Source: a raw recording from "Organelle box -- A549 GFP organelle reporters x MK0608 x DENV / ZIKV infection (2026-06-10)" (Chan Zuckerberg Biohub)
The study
Live A549 human lung adenocarcinoma cells carrying one GFP organelle marker and one mCherry virus reporter are imaged with or without dengue or Zika virus, in MK-0608 (an inhibitor of viral genome replication) or DMSO vehicle.

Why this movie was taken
It is one of 16 fields of the Zika plus 30 µM MK-0608 arm with this marker; the other arms are Zika with DMSO and uninfected with either treatment. Top left: GFP-SEC61B (endoplasmic reticulum), maximum projection, perhaps not the full cell depth. Top right: label-free phase, one plane. Bottom left: mCherry pAL17, a ZIKV translocation sensor; from general knowledge, such sensors are anchored in the ER and move into the nucleus once cut by viral protease. Bottom right: merge, GFP green, mCherry magenta. Four frames, at 0, 6, 12 and 18 h after the first; filming began a few hours after virus addition, and the virus dose is not given. 0.352 µm per pixel; spinning disk; gamma 0.7, fixed contrast, bright parts can saturate. Bleaching, drift and focus are uncorrected. Cells can move, divide or detach unseen between frames; fields of a well may overlap.

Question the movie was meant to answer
With Zika virus and MK-0608 present, do the sensor's location, the ER marker or the cells change over 18 h, and if so how?

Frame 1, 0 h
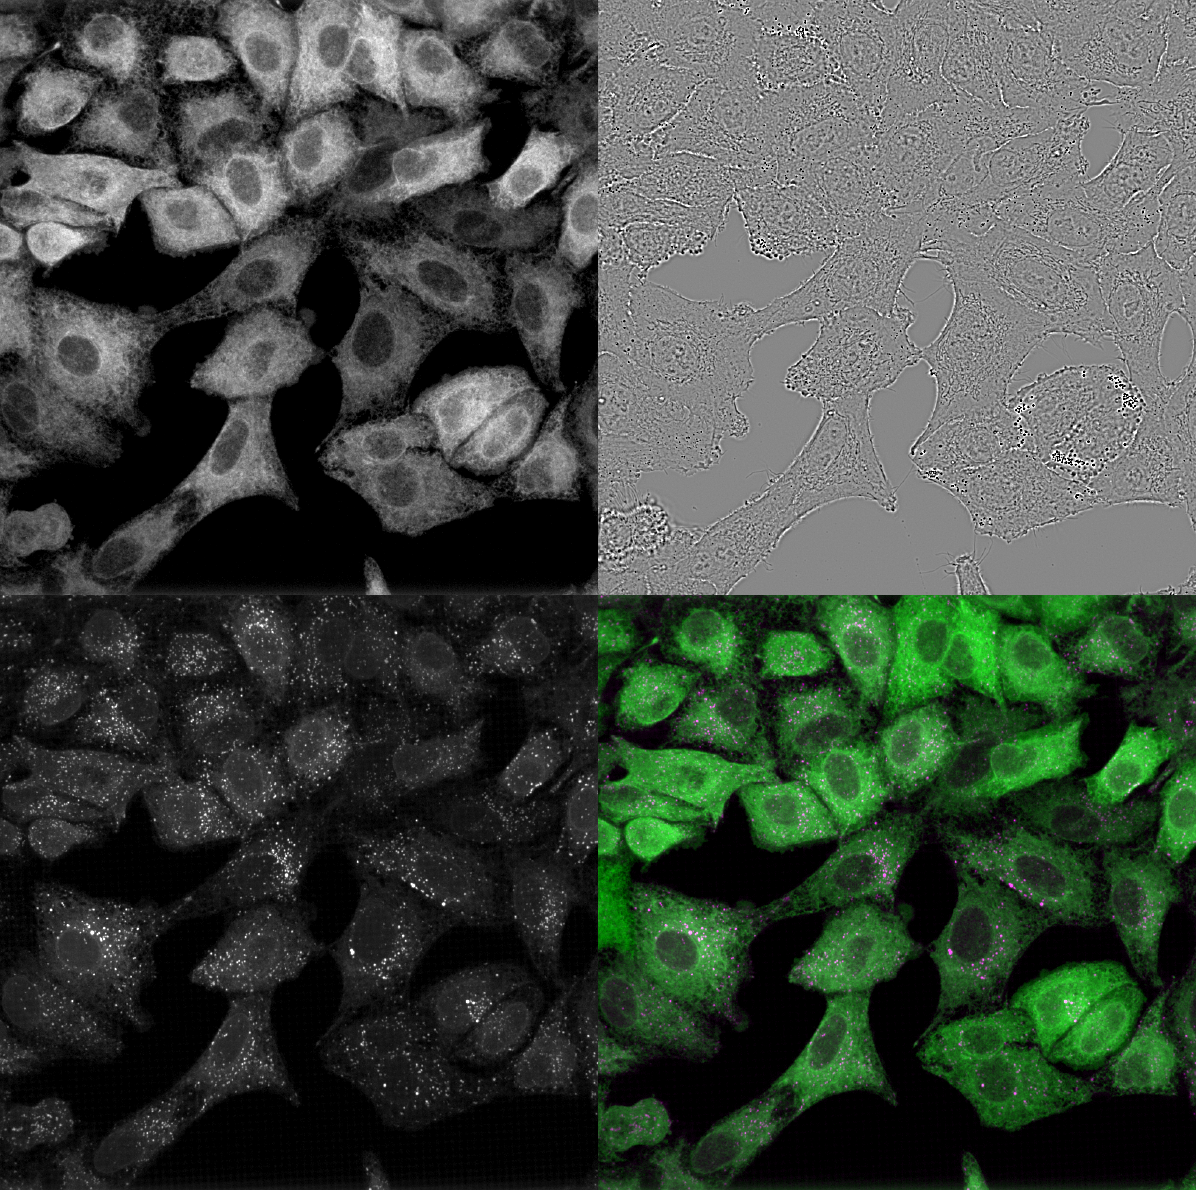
These A549 lung epithelial cells carry the ER that Zika virus depends on. In other work, the incoming RNA is translated at ER translocons, the viral protease NS2B-NS3 cuts the polyprotein, and NS5 polymerase copies the genome in pockets of remodelled ER membrane. SEC61B, a translocon subunit, marks that membrane; the pAL17 sensor should stay tethered there until viral protease releases its mCherry to the nucleus. MK-0608, an adenosine analogue, stops RNA synthesis by the polymerase. It does not block entry or first-round translation, so a little protease could still form, but without amplification probably too little to move much sensor.

At this start the ER looks ordinary: SEC61B forms a fine network thinning toward cell edges, rims the nuclei and leaves their interiors dim, with no obvious large perinuclear aggregates. Its level varies between cells, probably reflecting expression and cell thickness. The sensor shows faint cytoplasmic signal and many bright puncta, perhaps mCherry accumulating in lysosomes or aggregates; no nucleus is clearly filled, so there is no sign of widespread cleavage. Most cells are spread and attached around open gaps, though a few, including a tightly apposed pair, have granular or beaded margins. Which cells took up virus cannot be told here.

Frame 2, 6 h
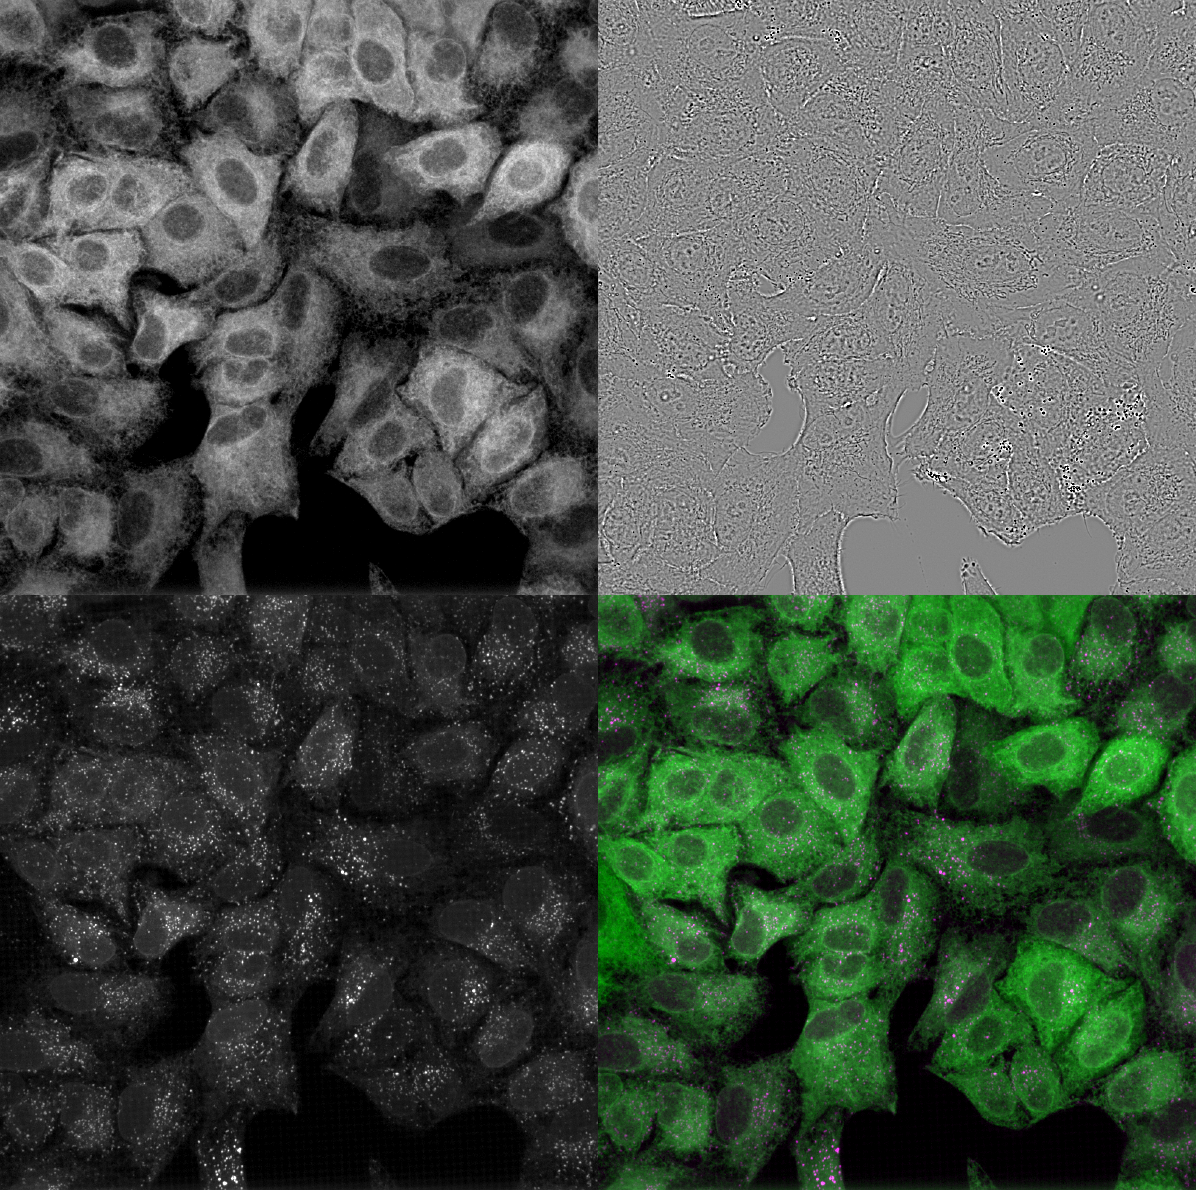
The A549 cells keep spreading, crawling and probably dividing, with no sign that Zika has taken over their ER. Cells have moved into the open gaps, which shrink from about 13% of the field to 5%, and more nuclei now occupy it. Adjacent small cells with similar nuclei, such as those stacked near the centre, could be recent daughters, but no mitosis was caught and migration from outside could also add cells. The tightly apposed pair has become more angular yet stays attached, although granular material persists around it.

SEC61B still forms a reticular network and nuclear rims, without obvious new perinuclear clumps. Sensor puncta remain cytoplasmic, often gathered beside the nucleus, and no nucleus clearly outshines its cytoplasm. At most, the lowest of the stacked cells, beside the gap, has a nucleus slightly brighter than its cytoplasm; faint nuclear signal also occurs in uninfected wells, so this is not evidence of cleavage. An infected field without drug already shows some filled nuclei and many bright juxtanuclear ER masses at this time, so the quiet here probably reflects MK-0608 limiting genome amplification rather than a virus too slow to trip the sensor. Fewer infected cells in this field would look the same.

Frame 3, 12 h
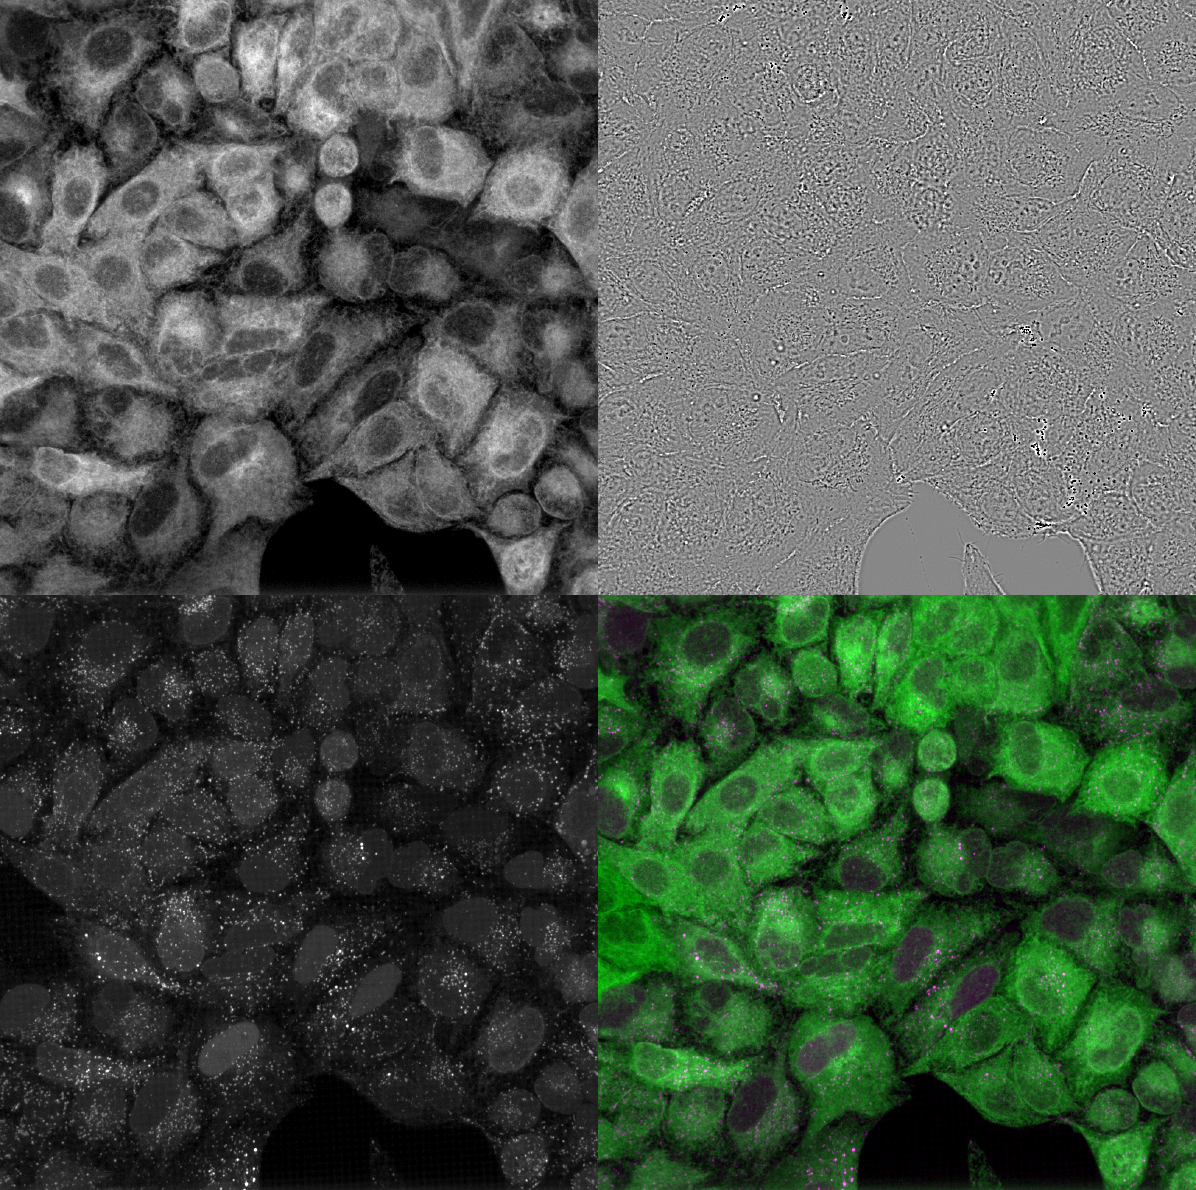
The sensor has begun entering nuclei in a subset of cells, the first sign here that Zika protease may be acting despite MK-0608. The spread cell with an indented nucleus beside the remaining gap now has a nucleus about four times brighter than its cytoplasm for mCherry, where six hours ago it was only slightly brighter. The elongated cells next to it and several others follow. About a quarter of measurable nuclei now stand well above their surroundings, against roughly one in ten or fewer in uninfected wells with or without the drug, so basal cleavage or free mCherry explains only part of the signal. In an infected field without drug most nuclei are already filled, which suggests that MK-0608 is delaying the virus.

SEC61B brightens in a band beside the nucleus in that indented cell and in several others. This resembles early ER remodelling by a flavivirus, but it is weak evidence: uninfected crowded cells also have a thicker, brighter ER beside the nucleus, and such cells are not clearly more common here.

Meanwhile the monolayer fills in, leaving gaps over only about 3% of the field, and two small, round, matched cells are probably new daughters. Growth continues without widespread death.

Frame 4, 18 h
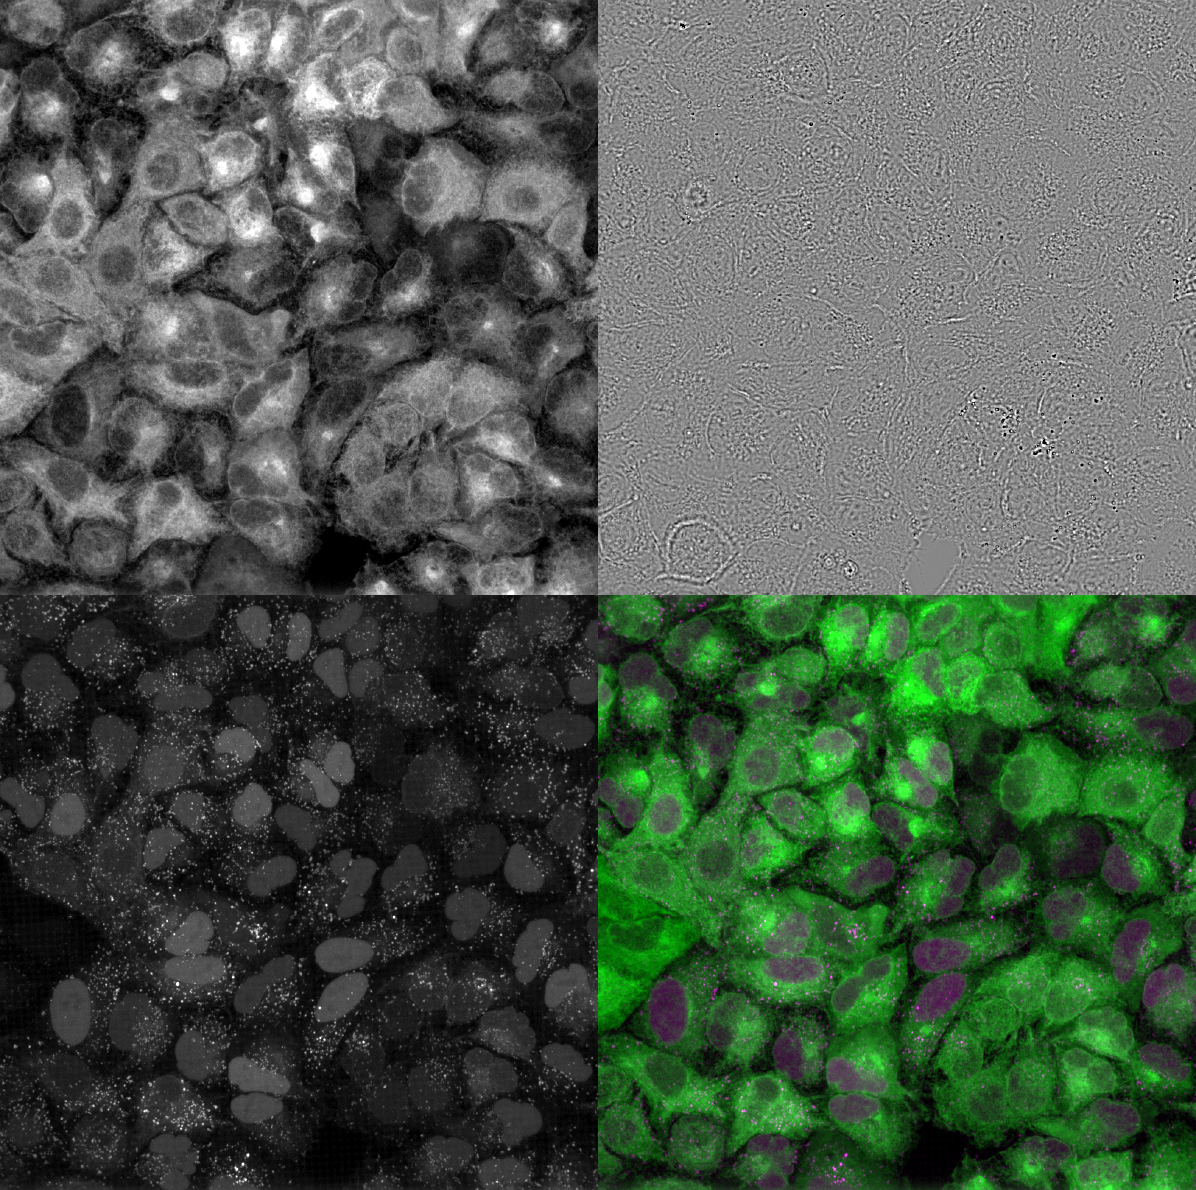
Zika protease now appears to be active in much of the monolayer, so MK-0608 is not fully blocking infection here. Sensor mCherry stands well above its surroundings in nearly 60% of measurable nuclei, up from about a quarter six hours ago, and more strongly, while cytoplasmic puncta persist. In many of the same cells, SEC61B has gathered into compact, bright masses beside the nucleus, often in its indentation, as expected when flaviviruses concentrate ER, non-structural proteins and double-stranded RNA there (PMC10754076).

Several crowded cells in the cluster by the shrinking gap, and two broad cells farther away, keep even, reticular ER and dim nuclei. Uninfected cells, including crowded ones given MK-0608, also lack widespread filled nuclei and compact masses, which argues against crowding, the drug itself or sensor leakage as the main cause. The pairing is imperfect: some bright nuclei lack a distinct ER mass, perhaps because cleavage becomes detectable first.

The gap has nearly closed. The round pair has probably respread, and the two adjacent cells now in its place have some of the brightest nuclei, with dense ER beside them. Widespread detachment is absent. An infected field without drug is further along, with over 80% of nuclei standing out, many of them deeply lobed, and blebs and fragments of dying cells, so MK-0608 has probably slowed the infection without stopping it.

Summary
Zika virus translates its proteins at the ER, where its protease should cut the tethered sensor and send mCherry to the nucleus, while MK-0608 should starve this process by blocking genome copying. At 0 h the A549 cells have reticular ER, and the sensor is cytoplasmic, much of it in puncta that uninfected cells also have. By 6 h they have spread into the gaps with no sensor release beyond uninfected background. At 12 h about a quarter of measurable nuclei stand well above their surroundings for the sensor, and SEC61B brightens beside some nuclei, though no more often than in uninfected wells. By 18 h nearly 60% of nuclei stand out, and many of those cells hold a compact SEC61B mass, as expected if viral proteins and replication membranes have reorganised the ER. Other cells keep dim nuclei and even ER. The gaps shrink from about 13% of the field to under 1% without widespread detachment, so the cells are changing while still attached and, probably, still dividing.

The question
Yes: the sensor and the ER both change. Sensor mCherry moves from cytoplasm into a subset of nuclei at 12 h and many at 18 h, and SEC61B shifts from a network to juxtanuclear masses, doubtfully at 12 h and clearly at 18 h. Cells become more numerous and crowded, without obvious widespread death. A second field of the same well follows the same course. Uninfected fields show neither change on this scale: at 18 h only about 10 to 16% of nuclei stand out, with or without MK-0608, so drug, crowding and sensor background are poor explanations. In a Zika field with DMSO, ER masses are already common at 6 h, about 80% of nuclei stand out at 12 h, and dying cells appear by 18 h. Infection therefore probably progresses despite 30 µM MK-0608, but some 6 to 12 h behind the untreated field. Partial inhibition is plausible, since half-inhibition elsewhere needs about 5 to 15 µM (PMC4862633). The comparison rests on few fields and single wells, and the DMSO field started denser, so the delay is approximate; no viral RNA or protein was measured. Waning drug activity is also possible.

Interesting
1. The tight cluster beside the gap largely keeps dim nuclei and reticular ER at 18 h, while nearby cells change. These cells could be uninfected, interferon-protected or poor sensor expressers; some already had faint sensor at 0 h, but their even ER argues that poor expression is not the whole story. The contrast is fairly clear; its cause is unknown. Stain for NS3, double-stranded RNA and interferon-induced proteins, and measure sensor level per cell.

2. Nuclei beside ER masses are often indented, and in the DMSO infection many become deeply lobed. In A549 cells, Zika replication membranes gather on one side of the nucleus at the microtubule-organizing centre, inside a vimentin cage (PMC13288479), so the mass or its cage may press on the nucleus. I am only moderately sure, because some indentations predate a clear mass and uninfected A549 nuclei can also be lobed. Image nuclei, vimentin and tubulin more often, then perturb the cytoskeleton.

3. Several adjacent nuclei at 18 h have matched sensor brightness. The two in place of the round 12 h pair fit daughters that inherited the same infection and sensor level. The pair near the centre does not: it appears to come from two elongated cells already separate at 12 h, so neighbours infected together can match too. My confidence is low because six-hour gaps hide lineage. Film every 10 minutes with a nuclear marker and compare true sisters with unrelated neighbours.

